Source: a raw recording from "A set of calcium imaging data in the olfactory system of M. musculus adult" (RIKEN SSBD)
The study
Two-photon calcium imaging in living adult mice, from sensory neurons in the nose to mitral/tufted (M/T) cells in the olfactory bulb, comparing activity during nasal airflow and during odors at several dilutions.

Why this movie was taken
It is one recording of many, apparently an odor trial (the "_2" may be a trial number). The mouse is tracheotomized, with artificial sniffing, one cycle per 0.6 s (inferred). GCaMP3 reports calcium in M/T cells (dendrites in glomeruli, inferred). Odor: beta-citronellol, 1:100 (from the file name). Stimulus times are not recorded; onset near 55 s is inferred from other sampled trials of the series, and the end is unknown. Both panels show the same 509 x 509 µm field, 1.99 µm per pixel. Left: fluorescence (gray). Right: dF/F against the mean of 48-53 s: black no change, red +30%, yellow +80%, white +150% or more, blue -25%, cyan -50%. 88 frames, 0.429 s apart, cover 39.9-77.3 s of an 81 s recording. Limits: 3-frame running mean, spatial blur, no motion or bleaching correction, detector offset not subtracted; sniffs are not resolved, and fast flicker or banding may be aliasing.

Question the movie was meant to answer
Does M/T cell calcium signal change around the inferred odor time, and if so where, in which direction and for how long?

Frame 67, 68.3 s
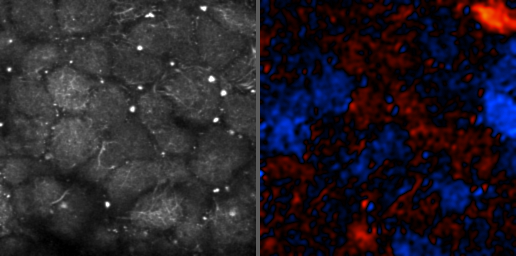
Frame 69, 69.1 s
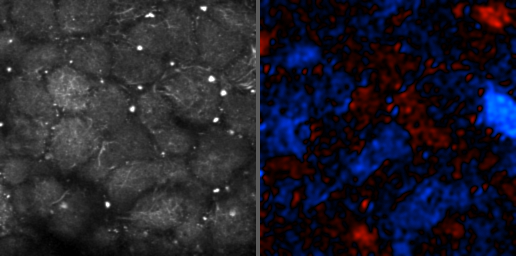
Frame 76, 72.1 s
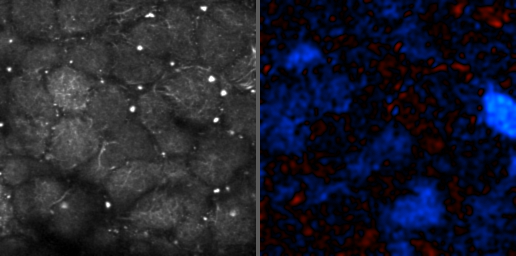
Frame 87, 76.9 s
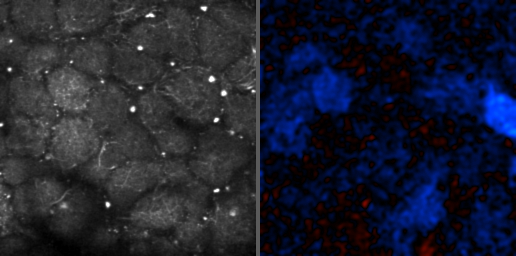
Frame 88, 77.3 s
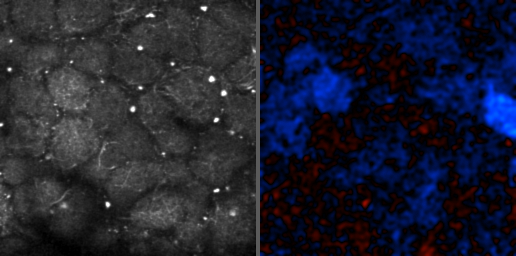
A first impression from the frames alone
Deep, long post-odor undershoot that does not scale with odor response size. Seen: the side-edge glomerulus responds less than the upper-corner one and weakens to about 20% during the odor, yet falls 25-30% below reference at 68.3-69.1 s and is still about 25% low at 77.3 s. The upper-corner glomerulus reaches reference without a clear undershoot, and the lower strand-rich one falls only about 10-15%. Established: indicator decay alone returns signal to baseline, not below it. Inference: undershoot depth may reflect how much airflow-driven activity a glomerulus had to lose plus receptor-specific adaptation. Consistent with this, the side-edge site also swings up near 49.4 s and down near 51.9 s before the odor. The upper-corner glomerulus also fluctuates before the odor without undershooting, so this cannot be the whole rule.

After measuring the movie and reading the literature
One glomerulus loses its sniff-like ripple after odor
In three trials of one mouse's olfactory bulb field, one odor-activated spot stayed about 28% dimmer after the odor than before it and lost nearly all of a ripple probably caused by sniffing, while another odor-activated spot kept both its brightness and its ripple.

The tests that would settle the mechanism could not be run: there is no sniff trace, no airflow-off movie and no sensory-terminal imaging. What follows is three trials of one field with one odor.

Seen. When beta-citronellol ends near 67-68 s, the upper-corner glomerulus, peaking at +137%, returns to reference. A right-edge one, peaking at only +95%, falls to 28% below it and is still about 25% below at the end of the clip; the strand-rich one falls about 13%. The first reader was right. The side undershoot recurs in 3 of 3 trials (-28%, -26%, -31%). Measured shifts would change it by at most 0.2%, and the side pre-odor trace is flat.

The reader guessed that depth depends on airflow-driven activity available to lose. Sniffs are too fast for this scan, but a 0.6 s cycle should alias to 0.66 Hz, and a sharp line sits there before odor. In the side glomerulus it drops to near noise in 3 of 3 trials (0.017-0.021 to 0.0025-0.0042; off-line median 0.0028), and stays at only 17-34% after correction for dimming. Three regions (upper, inhR75 and the odor-driven lower-left) keep 85% or more, so sniffing had not stopped.

Counts narrow the claim. Of four odor-activated regions with a clear line, two lose it below their whole pre-odor range in all trials and both undershoot; one, the strand glomerulus, loses it clearly in one trial of three yet always undershoots; one keeps it and does not undershoot. Averaged over trials, undershoot ranks closely with lost line across 11 odor-activated regions (0.98), but single trials give 0.55, 0.90 and 0.91, and cross-trial pairings 0.45-0.90. Peak predicts little (0.11-0.34). A left region also loses 28-41% of its line without a lasting odor response. Lost drive is thus the best account of the side glomerulus, not a proven general rule.

Untested. That the line is sniffing, and why it goes. Sensory adaptation and bulb inhibition look alike in mitral/tufted dendrites, and indicator nonlinearity may shrink ripple at low calcium. The analysis was chosen after seeing the effect. The running mean damps the line to 19% equally before and after, and cannot create a local loss; detector offset changes the percentages only.

The nearest opened paper, PMC13066794, already reports lasting post-odor suppression of activated glomeruli. What remains is the pairing with loss of a sniff-like line, not found in passages read; the probable source paper could not be read and may contain it.

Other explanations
1. Motion, bleaching, decay or edge effect: about 3% as main cause. Against: shift effect at most 0.2%, flat side pre-odor trace, repeats, same in inner and edge thirds. Defocus is not measured directly; local, repeating, glomerulus-shaped change makes it unlikely. Decay alone cannot go below baseline (established).
2. Bulb inhibition or mitral/tufted after-hyperpolarization with sensory input preserved: about 40%. It predicts the same mitral/tufted signal and cannot be separated here.
3. Sensory-neuron adaptation or lingering odor at the receptor: about 45%. For: tile correlation with within-odor decline 0.45-0.63. Against as sufficient: sp237b declines 85% but undershoots 7%, though it had almost no line to lose.
4. Sniffing changed or stopped: about 3%. Upper (180,30), inhR75 and lower-left keep the line. A modest change in depth is not excluded, as left and lower-right regions weaken.
5. Indicator nonlinearity at low calcium: about 15% as major contributor. After dividing by current brightness the side line is still only 17-34%, but this does not correct a supralinear indicator.
6. Neuropil or detector offset: offset changes the percentage, not the sign. Proper neuropil subtraction was not done; strand at similar baseline brightness falls half as far.

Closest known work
Nearest: PMC13066794 (passages opened). Mouse mitral/tufted glomerular dendrites with GCaMP6f: ON responders are suppressed after odor, and OFF patterns persist long after. Same: persistent post-odor suppression of an activated glomerulus. Left as new: pairing of its depth with loss of a sniff-like line, and the contrast with an odor-activated glomerulus that keeps both.

PMC13116878 (passages): basal glomerular activity is uneven, partly airflow-driven, and allows graded decreases; no such post-odor time course in passages read.

PMC8059884 (passages): suppressive mitral/tufted calcium is nearly always accompanied by lower glutamate input; sensory adaptation is one proposed cause.

PMC3578271 (passages): respiration-locked background spiking and OFF or inhibited juxtaglomerular cells.

PMC4585128 (opened, a check, search terms not matched; abstract): habituation after 30 s odor reflects reduced peripheral input.

PMC3610170, PMC4672005, PMC5719977, PMC6397952, PMC11908152 (passages): sniff-dependent, adapting or heterogeneous responses; this pairing not in passages read.

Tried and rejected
Rejected as main causes: motion and bleaching, gray-level clipping and globally stopped sniffing, ROI edge effect and detrending choice. Rejected: peak as main predictor across ROIs. Fraction of within-odor decline is an inconsistent predictor (0.40-0.59).
Measurements against my reading: main-trial correlation with lost line only 0.55 and cross-trial as low as 0.45; strand line intact in main trial; left region loses line without a lasting odor response; lower-right line weakens to 0.60-0.69 in two trials.
Not possible: sniff identification, airflow-off control, sensory-terminal imaging, offset correction, true neuropil subtraction, minutes-long recovery.
Processing: the 3-frame mean passes only 19% of a 0.66 Hz signal, equally before and after; it cannot create a loss specific to one glomerulus. Aliasing moves the frequency, so waveform and phase are not interpretable. The single plane and the 77.3 s cut limit depth and recovery.

